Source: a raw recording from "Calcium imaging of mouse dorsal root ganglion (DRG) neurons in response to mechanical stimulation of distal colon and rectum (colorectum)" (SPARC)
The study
The authors harvested mouse colorectum with spinal nerves and T12 to S1 DRGs attached, kept them in 32–34°C Krebs solution, and imaged ganglia while stimulating the colorectum mechanically and then chemically, to characterise colorectal afferents and map them across ganglia.

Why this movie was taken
It is one of many routine recordings, not chosen for what it shows. It films the L5 DRG of mouse 20200612 (female, 20.1 weeks, zymosan group; the record does not explain the group). VGLUT2-Cre × Ai95D sensory neurons express GCaMP6f, brighter when calcium rises. Widefield. The stimulus, inferred from the file name, is probably graded distension (15 to 60 mmHg); onset times are not recorded. Top: fluorescence as deposited, reduced in size. Bottom: the same field aligned, showing local rise over baseline relative to surroundings (black none, white 4%), lightly smoothed; it hides field-wide changes, and movement, focus shifts or debris can light it up. Rings or crescents appearing with tissue shifts are probably dust. 175 frames, 0 to 34.8 s, one kept in 12, so brief events may be missed. Scale not recorded; the record's pixel size and frame rate do not fit this file. Only a small share of the neurons serve the colon.

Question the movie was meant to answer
Do any neurons in this ganglion change calcium during the recording and, if so, which, when and how?

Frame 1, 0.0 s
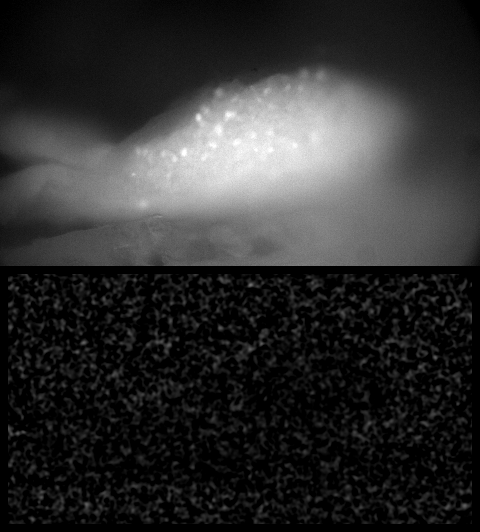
The L5 dorsal root ganglion holds the cell bodies of sensory neurons, each sending one axon branch to the periphery and another to the spinal cord. The ganglion swells out from strands of nerve or root, and a few dozen somata stand out along one flank and toward the strands; the far end is blurred, so neurons there or deeper could respond unseen. Most DRG neurons use VGLUT2 to load glutamate, so GCaMP6f should be in many of them, whatever organ they serve. The brightest somata need not be active: resting brightness also reflects expression level and focus.

When the colorectum is stretched, mechanically gated channels in colonic afferent endings should depolarise them and trigger spikes. In other DRG recordings, spikes that invade the soma open voltage-gated calcium channels, and GCaMP6f brightens within a fraction of a second and dims over about a second once firing stops. Graded pressure would therefore reveal thresholds and whether firing adapts. Few L5 neurons are expected to respond, since this ganglion mainly serves hindlimb and colonic afferents are a minority.

For now the ganglion appears quiet: the rise-over-baseline map shows only fine noise everywhere, with no soma-sized spot over the neurons. Whether distension has begun is unknown.

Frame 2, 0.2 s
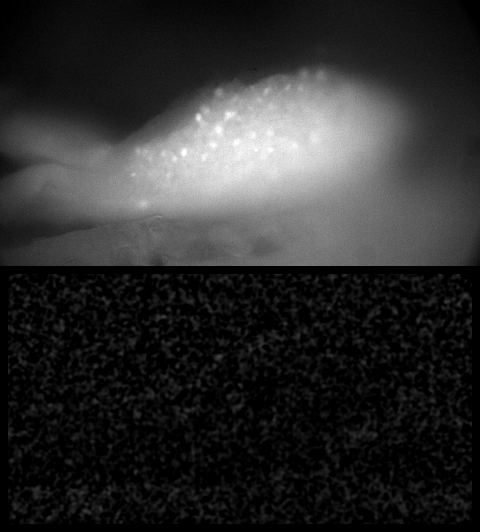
The ganglion stays quiet over these 0.2 s: the same somata stand out at about the same brightness, and the rise-over-baseline map holds only fine flicker, slightly weaker than before, with no soma-sized spot over any neuron. GCaMP6f can brighten within such an interval, so none of the neurons in focus has begun a burst strong enough to load its soma with visible calcium.

That is not proof of electrical silence. In a similar mouse preparation a single spike usually lifted somatic GCaMP6f by more than 3% for 1 to 2 s (PMC6513768), so even one spike should often show in a focused soma. Out-of-focus glow can dilute it, though, and spikes can pass along the axon without fully invading the soma, which sits on a side branch. The quiet fits either a colon not yet distended or a pressure still below the threshold of any colonic afferents here, and two frames cannot separate these.

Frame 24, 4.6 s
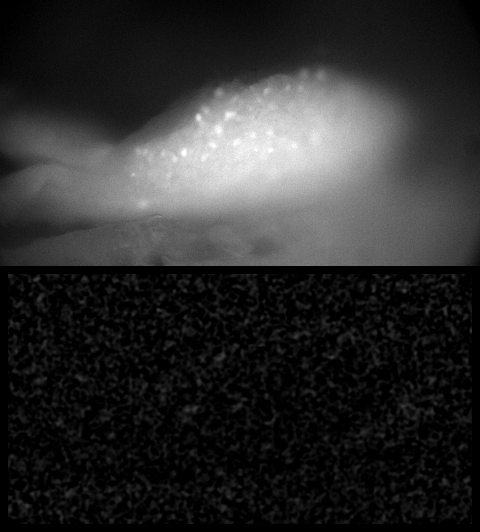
The ganglion remains quiet through 4.6 s. The same somata keep their brightness relative to their neighbours, and no soma-sized spot stands clear of the flicker in the rise-over-baseline map. Two very faint patches, one among the somata toward the strands and one at the upper margin, stay at about the strength of the noise, so I would not call either a calcium response. A weak grain along the blurred far edge follows the tissue border and outlines no cell; its cause is unclear, because the ganglion and the tissue beneath it have not moved measurably so far.

This longer quiet says more than the first fraction of a second did. A neuron firing steadily for a second or more should have kept its GCaMP6f bright across several of these samples, so sustained firing is unlikely among the somata in focus, and none shows obvious ongoing discharge. Sparse spikes, or neurons deeper in the ganglion, could still be missed. The stillness of the tissue suggests a pre-stimulus baseline, since a colon being inflated might be expected to tug on the attached nerves, but this is only a guess.

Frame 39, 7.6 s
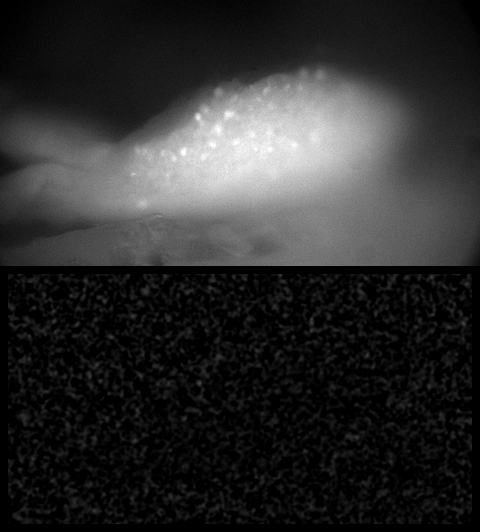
The ganglion starts to move while its neurons stay silent. It creeps from about 5.8 s and by 7.6 s has shifted toward its upper margin and the strands, by roughly a tenth of the width of a focused soma, and the tissue beneath moves with it. A colon beginning to fill could pull on the attached nerves and tissue in this way, though bath or chamber movement could too, and a first small shift cannot tell them apart.

No calcium response accompanies it. The in-focus somata keep their relative brightness, and no soma-sized spot in the rise-over-baseline map outlasts the flicker; neither of the two faint patches has grown into a lasting rise, as continued firing would produce. The weak grain at the blurred far border lingers until about 6.6 s and then fades. It is spread along the tissue edge, not confined to a cell body.

The quiet now spans nearly eight seconds, so ongoing discharge strong enough to load these somata is unlikely. If the colon is now being stretched, any colonic afferents in focus are probably below threshold or firing too sparsely to detect.

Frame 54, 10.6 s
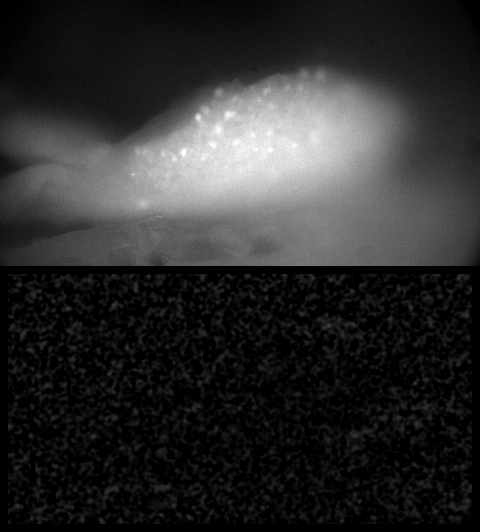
The ganglion is held in its shifted position until 10.4 s and slips back by 10.6 s, about 4.8 s after it began to creep, yet no L5 soma responds. A pull that is held and then let go is what a pressure step in the colon could produce through the attached nerves and tissue. Related recordings used distending steps of 5 s, rising from 15 mmHg (PMC6513768), so this is possibly the lowest step, although the pressure itself is not recorded.

The in-focus neurons keep their relative brightness throughout, and no compact rise stands above the flicker over any of them. If this was a 15 mmHg step, the silence is unsurprising, because the few L5 colonic afferents found in that earlier work all had high thresholds.

At 10.6 s a weak, diffuse grain returns along the blurred far part of the ganglion, on both its upper and lower margins. A firing neuron should brighten as one soma-sized spot, or a soft blob if out of focus, whereas this grain is spread along the border on two sides and appears as the tissue slips back, so movement explains it better.

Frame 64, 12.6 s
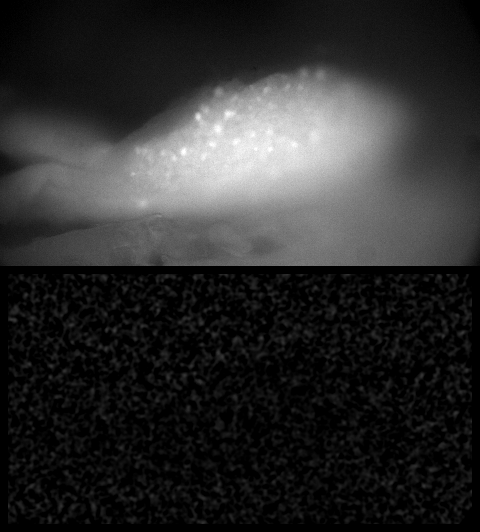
The ganglion rests near its starting place until about 12.0 s, then shifts a second time in the same direction, and by 12.6 s it has already gone further than before. The in-focus L5 neurons do not respond: their somata keep their relative brightness, and no compact rise stands above the flicker. If the shifts are distensions transmitted along the attached tissue, a second and probably higher step is starting.

The diffuse grain at the blurred far end mostly fades after 10.6 s, but one faint patch on its lower flank stays in roughly the same place until about 12.2 s and is lost in the noise by 12.6 s. A deep, out-of-focus neuron firing weakly could give such a soft blob, with its calcium then cleared by pumps and exchangers. However, the patch barely exceeds the flicker, has no resolvable soma beneath it, strengthened as the tissue came to rest and is lost just as the tissue moves again. It therefore follows the position of the ganglion, and I would not count it as a response.

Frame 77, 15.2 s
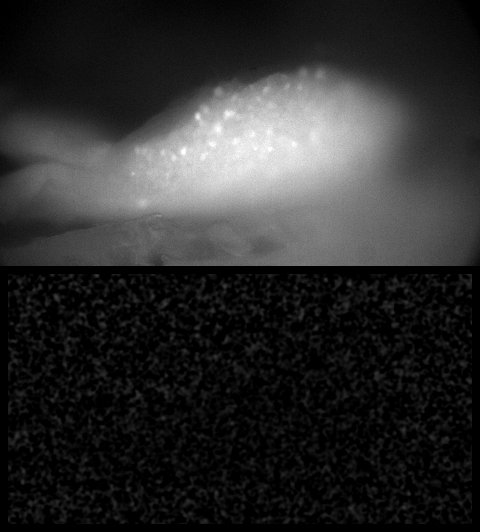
The L5 neurons stay quiet while the ganglion is held in its second, larger displacement. The shift is now about a fifth of a soma width, nearly twice the first, and is held almost steady from 12.8 to 15.2 s. A larger, held pull is what a higher distending pressure would be expected to give, though bath or chamber movement is not ruled out.

The in-focus somata keep their relative brightness to within about 1%, and the rise-over-baseline map shows only flicker that changes pattern from one sample to the next, with no compact rise held over any cell body. The faint patch on the lower flank of the blurred far end does not recur, and the border grain that came with it is also absent.

If this is the second step of the usual series, 30 mmHg, it would already lie in the range called noxious for mouse colorectum (PMC6513768). The silence would then suggest that few or no focused cells are colonic afferents with thresholds this low, or that they fire too sparsely to see.

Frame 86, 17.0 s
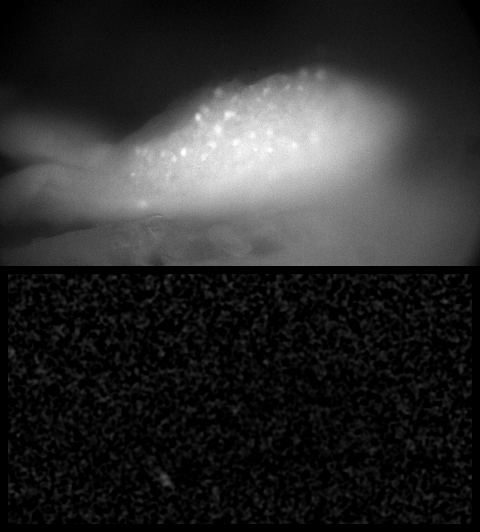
A possible neuron lights up: the in-focus L5 somata stay quiet to 17.0 s, but a compact rise appears for the first time on the lower border of the ganglion near the strands. It emerges from the flicker at about 16.2 to 16.4 s, is clear by 16.6 s and peaks at 16.8 s at roughly 1.5% above its surroundings.

An onset over about half a second would suit GCaMP6f reporting a short run of spikes. Movement does not explain it well. The ganglion is still held steady in its second displacement while the spot brightens, and slips back only between 16.8 and 17.0 s; neighbouring stretches of the same border do not brighten. Dust fixed on the optics should also change only when the tissue moves.

Still, the rise is slightly elongated and lies at the tissue fold, beyond the nearest visible soma, which does not brighten itself. An out-of-focus or hidden neuron is the simplest reading, but debris passing over the fold could look similar. The onset late in the hold is not what a plain response to the start of a distension would give.

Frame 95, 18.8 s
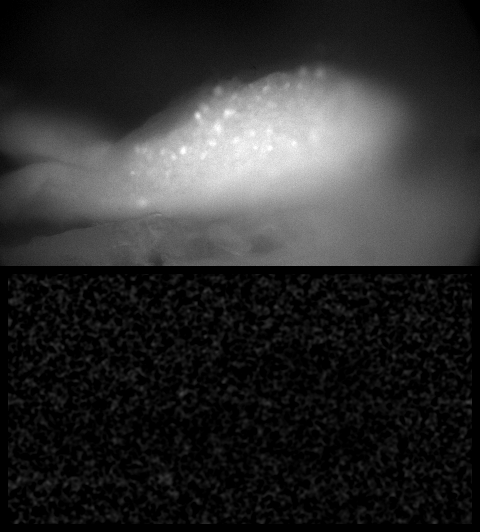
The candidate neuron at the lower border dims but does not go out. The rise falls from its peak to a little over half by 17.6 s and then stays near that level to 18.8 s. In a similar preparation GCaMP6f in DRG somata usually returned to baseline within 1 to 2 s (PMC6513768), so the first fall suits the end of a burst, while the remaining plateau would need continued sparse firing.

The plateau also tests movement. The ganglion rests near its starting place from 17.0 to 18.4 s and then shifts a third time, by about two-fifths of a soma width, between 18.6 and 18.8 s. The spot neither drops at the release nor jumps at the new shift, so it does not follow tissue position. I therefore lean toward an out-of-focus neuron, with drifting debris still possible since no soma is resolved there.

The in-focus L5 somata keep their relative brightness. The first faint traces of hollow arcs in the soma field appear at 18.8 s with the shift. If the third shift is another, higher distension, it has not yet recruited a focused cell, but it has barely begun.

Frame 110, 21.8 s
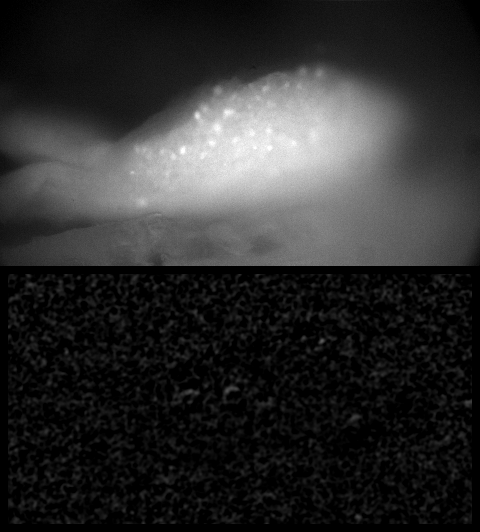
The candidate neuron at the lower fold brightens a second time, from 20.2 to about 21.0 s, to nearly its earlier peak, then weakens again by 21.8 s. The ganglion is held almost still in its third displacement meanwhile, so the shift itself does not explain the change. Two rises separated by a plateau would suit a neuron firing unevenly; debris hovering there remains the alternative.

The in-focus L5 somata show no convincing calcium response. The other new signals all arrived with the shift at 18.8 to 19.0 s and simply stay on. The clearest are two thin arcs in the middle of the soma field. GCaMP6f fills the cytoplasm, so a firing neuron should brighten as a filled spot, whereas these arcs are hollow and curve the same way; dust left misaligned by the shift explains them better.

Faint glints by the somata on the upper margin, and a slight brightening of the isolated soma near the strands, began in the same step and are probably changes of focus or edge. A glint low in the blurred far end, clearest at 21.8 s, outlines no soma and cannot be called firing.

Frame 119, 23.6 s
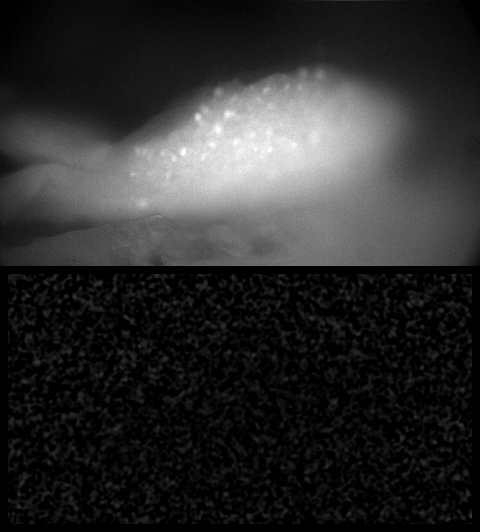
The L5 ganglion is let go from its third displacement between 23.4 and 23.6 s, about 4.8 s after it shifted, and the signals that came with that shift leave with it. The two arcs in the soma field hold their hollow form to the end of the hold, then vanish together. Two neurons would have to stop firing at the same moment, and GCaMP6f in a soma would dim more gradually while calcium was cleared, so dust brought back into register explains the arcs better. The glints beside somata on the upper margin, the faint glint low in the blurred far end and the slight rise of the isolated soma near the strands go at the same step, and are also better explained by position or focus.

The candidate neuron at the lower fold behaves differently: its signal sinks gradually from about 22 s and is mostly gone by 23.2 s, before the release. A slow decline without movement suits firing that tails off, though it would also suit debris drifting away.

The focused somata still show no convincing response, so if the hold was a distension, it drove none of them to a sustained discharge.

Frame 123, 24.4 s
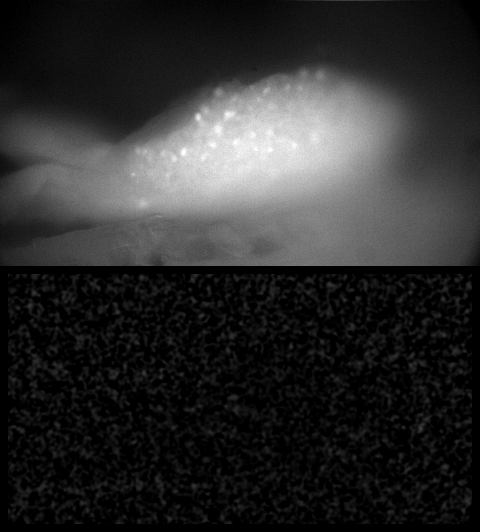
The in-focus L5 neurons stay quiet from 23.6 to 24.4 s: their somata keep their relative brightness, and no compact rise stands clear of the flicker over any of them. The ganglion is back near its starting place and creeps only slightly. The arcs and upper-margin glints do not return while it rests, which fits the reading that they came from displacement, since steadily firing neurons would have no reason to fall silent just as the tissue was let go. The candidate at the lower fold is nearly dark as well, having ebbed beforehand.

A very faint patch lies between bright somata in the middle of the field at 24.2 and 24.4 s. It is about as weak as the surrounding flicker and fills no cell body, so I do not count it as a response. If a neuron there were starting to fire, GCaMP6f should next brighten a whole soma; a hollow arc would instead point back to dust or movement.

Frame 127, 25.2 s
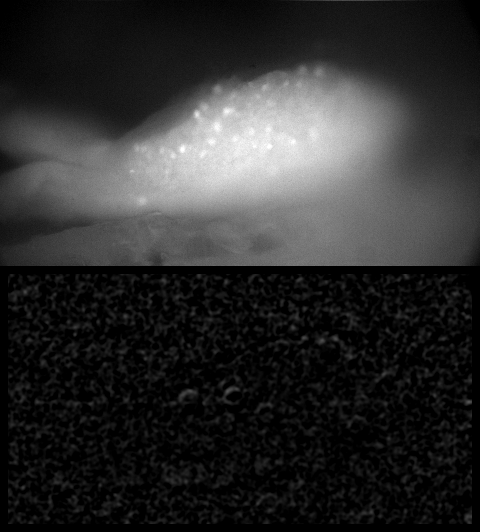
The in-focus L5 neurons still show no convincing calcium response as the ganglion makes its fourth and largest shift. It lies nearly still to 25.0 s, then jumps toward its upper margin and the strands by 25.2 s, by about six-tenths of a soma width, and the tissue beneath moves with it. In that same sample two hollow arcs reappear together in the soma field, with weaker arcs nearby and a broken line of glints along the upper margin. Neurons newly loaded with calcium should brighten as filled cell bodies, each at its own time, and these do neither. Dust put out of register remains the best explanation for the arcs, with cell edges or focus producing the margin glints. The faint patch between somata at 24.4 s faded without filling a cell.

The shifts now form a series: starts about 6.5 s apart, three earlier holds each let go after roughly 4.8 s, and each shift larger than the last. This closely matches the four rising 5 s pressure steps of the published protocol (PMC6513768), so distension pulling on the attached tissue is the likely cause, and this jump is probably the 60 mmHg step. One sample is too short to judge any response to it.

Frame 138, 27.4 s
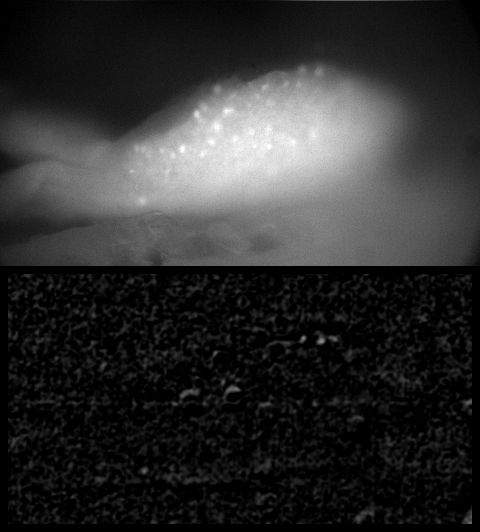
The L5 neurons still give no clear calcium response while the ganglion is held in its largest displacement, probably the highest pressure step, when high-threshold colonic afferents should be most likely to fire. Three compact glints on the upper margin strengthen by 25.6 s and hold to 27.4 s, two of them at visible somata. Steady firing could keep GCaMP6f bright this long. But they rose together with the shift, a thin line joins them along the tissue border, and those somata look narrower and crisper while many cells in the middle of the field lose sharpness. A tilt of the ganglion that brings the margin into focus therefore explains them better than neurons recruited at once.

The isolated soma near the strands also brightens, by about 2% against its surroundings. Its rise begins with the jump at 25.2 to 25.4 s, and its core gains without its outer skirt widening, so focus is the likelier cause. If either signal is calcium, it should fade on its own time course; loss when the tissue moves back would favour displacement.

The compact spot at the lower fold does not return; only a broad, weak band along the border brightens, as movement would produce.

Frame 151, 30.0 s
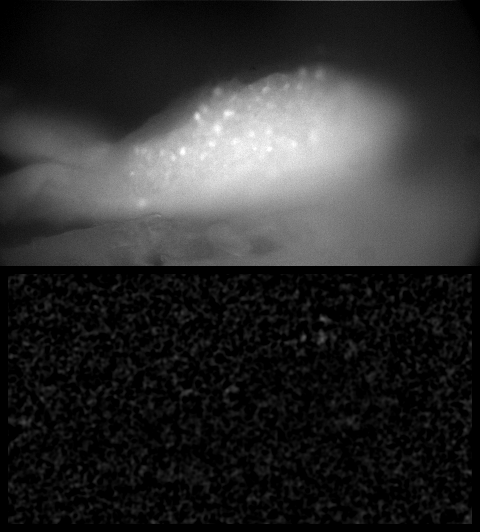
The displaced ganglion slips back between 29.8 and 30.0 s, about 4.8 s after its jump, and nearly all the signals that came with the jump collapse in that step, so they now read as displacement and not as neurons firing. Until then the hollow arcs, the upper-margin glints and the spot on the isolated soma near the strands held their places. Separate afferents would not be expected to stop together just as the tissue moved, and GCaMP6f in these somata should take 1 to 2 s to dim (PMC6513768), whereas the isolated soma loses its rise within one or two samples. At 30.0 s the tissue still has over a third of its displacement left, which accounts for the faint remnants of arcs and glints.

One small patch differs: just beyond the upper margin, outside the ganglion's border, it strengthens from about 29.4 s and outlasts the slip. It lies over dim bath where small changes look large, so I do not count it as a neuron.

The in-focus L5 neurons therefore show no convincing response to the largest displacement. Its duration and its place in the rising series make a held distension, pulling through the attached tissue, the likely cause.

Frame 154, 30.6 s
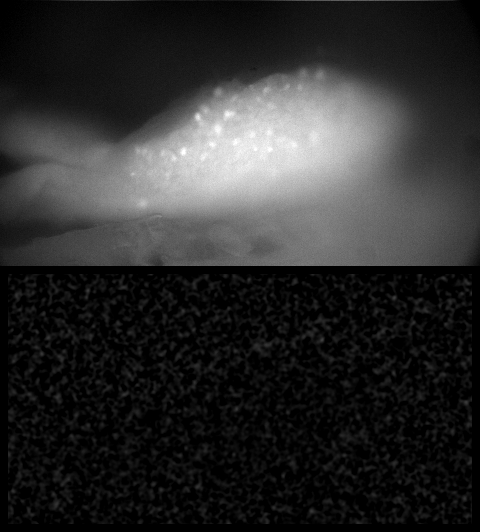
The L5 neurons are quiet again by 30.6 s: the in-focus somata keep their relative brightness, and no compact rise stands clear over any of them. A very faint remnant beside one upper-margin soma persists to 30.6 s, while the other glints and the arcs sink into the flicker by about 30.2 to 30.4 s. GCaMP6f clearing after a burst could leave such a tail. But the ganglion is still creeping back over the same interval, with nearly half the displacement left at 30.0 s lost by 30.6 s, so the end of the displacement remains the simpler explanation. The small patch beyond the upper border fades by 30.6 s too.

A very faint, diffuse patch lies just inside the upper border at 30.4 and 30.6 s. It barely exceeds the flicker and outlines no cell body, so I do not count it as firing. A real discharge there should strengthen, or at least persist, while the tissue rests.

If the pressure has been released, no focused neuron shows a discharge at its end either.

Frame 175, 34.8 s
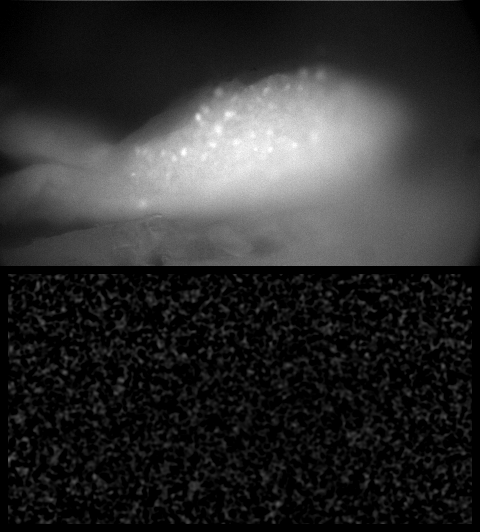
The L5 neurons end the recording as quiet as they began. From 30.6 to 34.8 s the in-focus somata keep their relative brightness, no rise fills a cell body, and the faint patch inside the upper border does not strengthen, so it was not the start of a discharge. The ganglion relaxes slowly to near its starting place and is not displaced again. The coarser grain at 34.8 s covers the dark bath as well as the ganglion, so it is noise, probably from less smoothing at the end of the record.

Across the whole movie, no focused soma shows a convincing calcium response. The tissue was displaced four times, each time further and for close to 5 s, which is best read as four rising distension steps, so an unstimulated colon is unlikely to explain the silence. The arcs, margin glints and isolated-soma spot came and went with those displacements. The lower-fold rise of 16.2 to about 23 s did not, and is the one candidate neuron, though it followed no single step and did not recur in the largest.

This fits earlier work in which only 7 of 791 colorectal afferents lay in L5 (PMC6513768). Colonic afferents outside focus, or firing too weakly to see, are not excluded.

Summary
L5 sensory neurons should report colorectal stretch through a chain: mechanically gated channels depolarise colonic endings, spikes reach the soma, calcium enters, and GCaMP6f brightens. This movie shows no convincing sign that the chain reached the focused somata, although the colon was very probably distended. The ganglion and the tissue beneath it were displaced four times, from about 5.8, 12.2, 18.6 and 25.0 s, each time held for about 4.8 s and let go. The shifts grew from about a tenth of a soma width to a fifth, two-fifths and six-tenths. That closely matches the published series of 5 s steps at 15, 30, 45 and 60 mmHg (PMC6513768). Hollow arcs, upper-margin glints and a spot on an isolated soma came with the third and fourth shifts and left when the tissue slipped back at 23.6 and 30.0 s, so dust and focus explain them. One signal did not follow the tissue: a compact rise at the lower fold began at 16.2 to 16.4 s, peaked at 16.8 s near 1.5%, partly faded, brightened again at 20.2 to 21.0 s and was mostly gone by 23.2 s.

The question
I saw no focused neuron with a convincing calcium change. There is one candidate: the lower-fold spot, possibly an out-of-focus neuron. Its onset came before the second release, it crossed that release and the third shift without a jump, and neighbouring stretches of the fold stayed flat. It is not a plain distension response, because it began late in the second hold, outlasted it and did not recur in the fourth. Strong sustained discharge is unlikely in the focused somata. A single spike usually gives more than 3% for 1 to 2 s in such somata (PMC6513768), long enough to span several kept frames, so many isolated spikes should also have shown; weaker ones, deep or blurred neurons and field-wide changes could be missed. The silence fits the rarity of L5 colonic afferents, 7 of 791 in that work, all with high thresholds.

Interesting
1. The ganglion's movement probably records the stimulus. The shifts rise in four regular steps; a second distension recording of this mouse's L5 ganglion shows the same staircase, and a shear-flow recording of it does not. I am sure of the movement and fairly confident that distension causes it, by a pull through nerves or surrounding tissue. Pressure recorded together with tracking of ganglion, nerve and chamber would test this and could time other files.

2. The lower-fold rise could be a hidden neuron firing unevenly, whether colonic, serving another organ or spontaneously active; debris drifting over the fold is the main alternative. My confidence in a neuron is moderate. In a T13 recording from another mouse, responding cells also lit up as compact spots that faded over one to a few seconds, but more brightly. Full-rate frames, refocusing there and repeated distension, with and without nerve block, would separate these.

3. Neighbouring somata differ lastingly in resting brightness without visible transients. This could reflect reporter expression, focus or resting calcium. The difference is clear; its cause is unknown. A calcium-independent co-label, confocal sections and a final depolarisation with high potassium would distinguish these and confirm that the dim cells can respond.

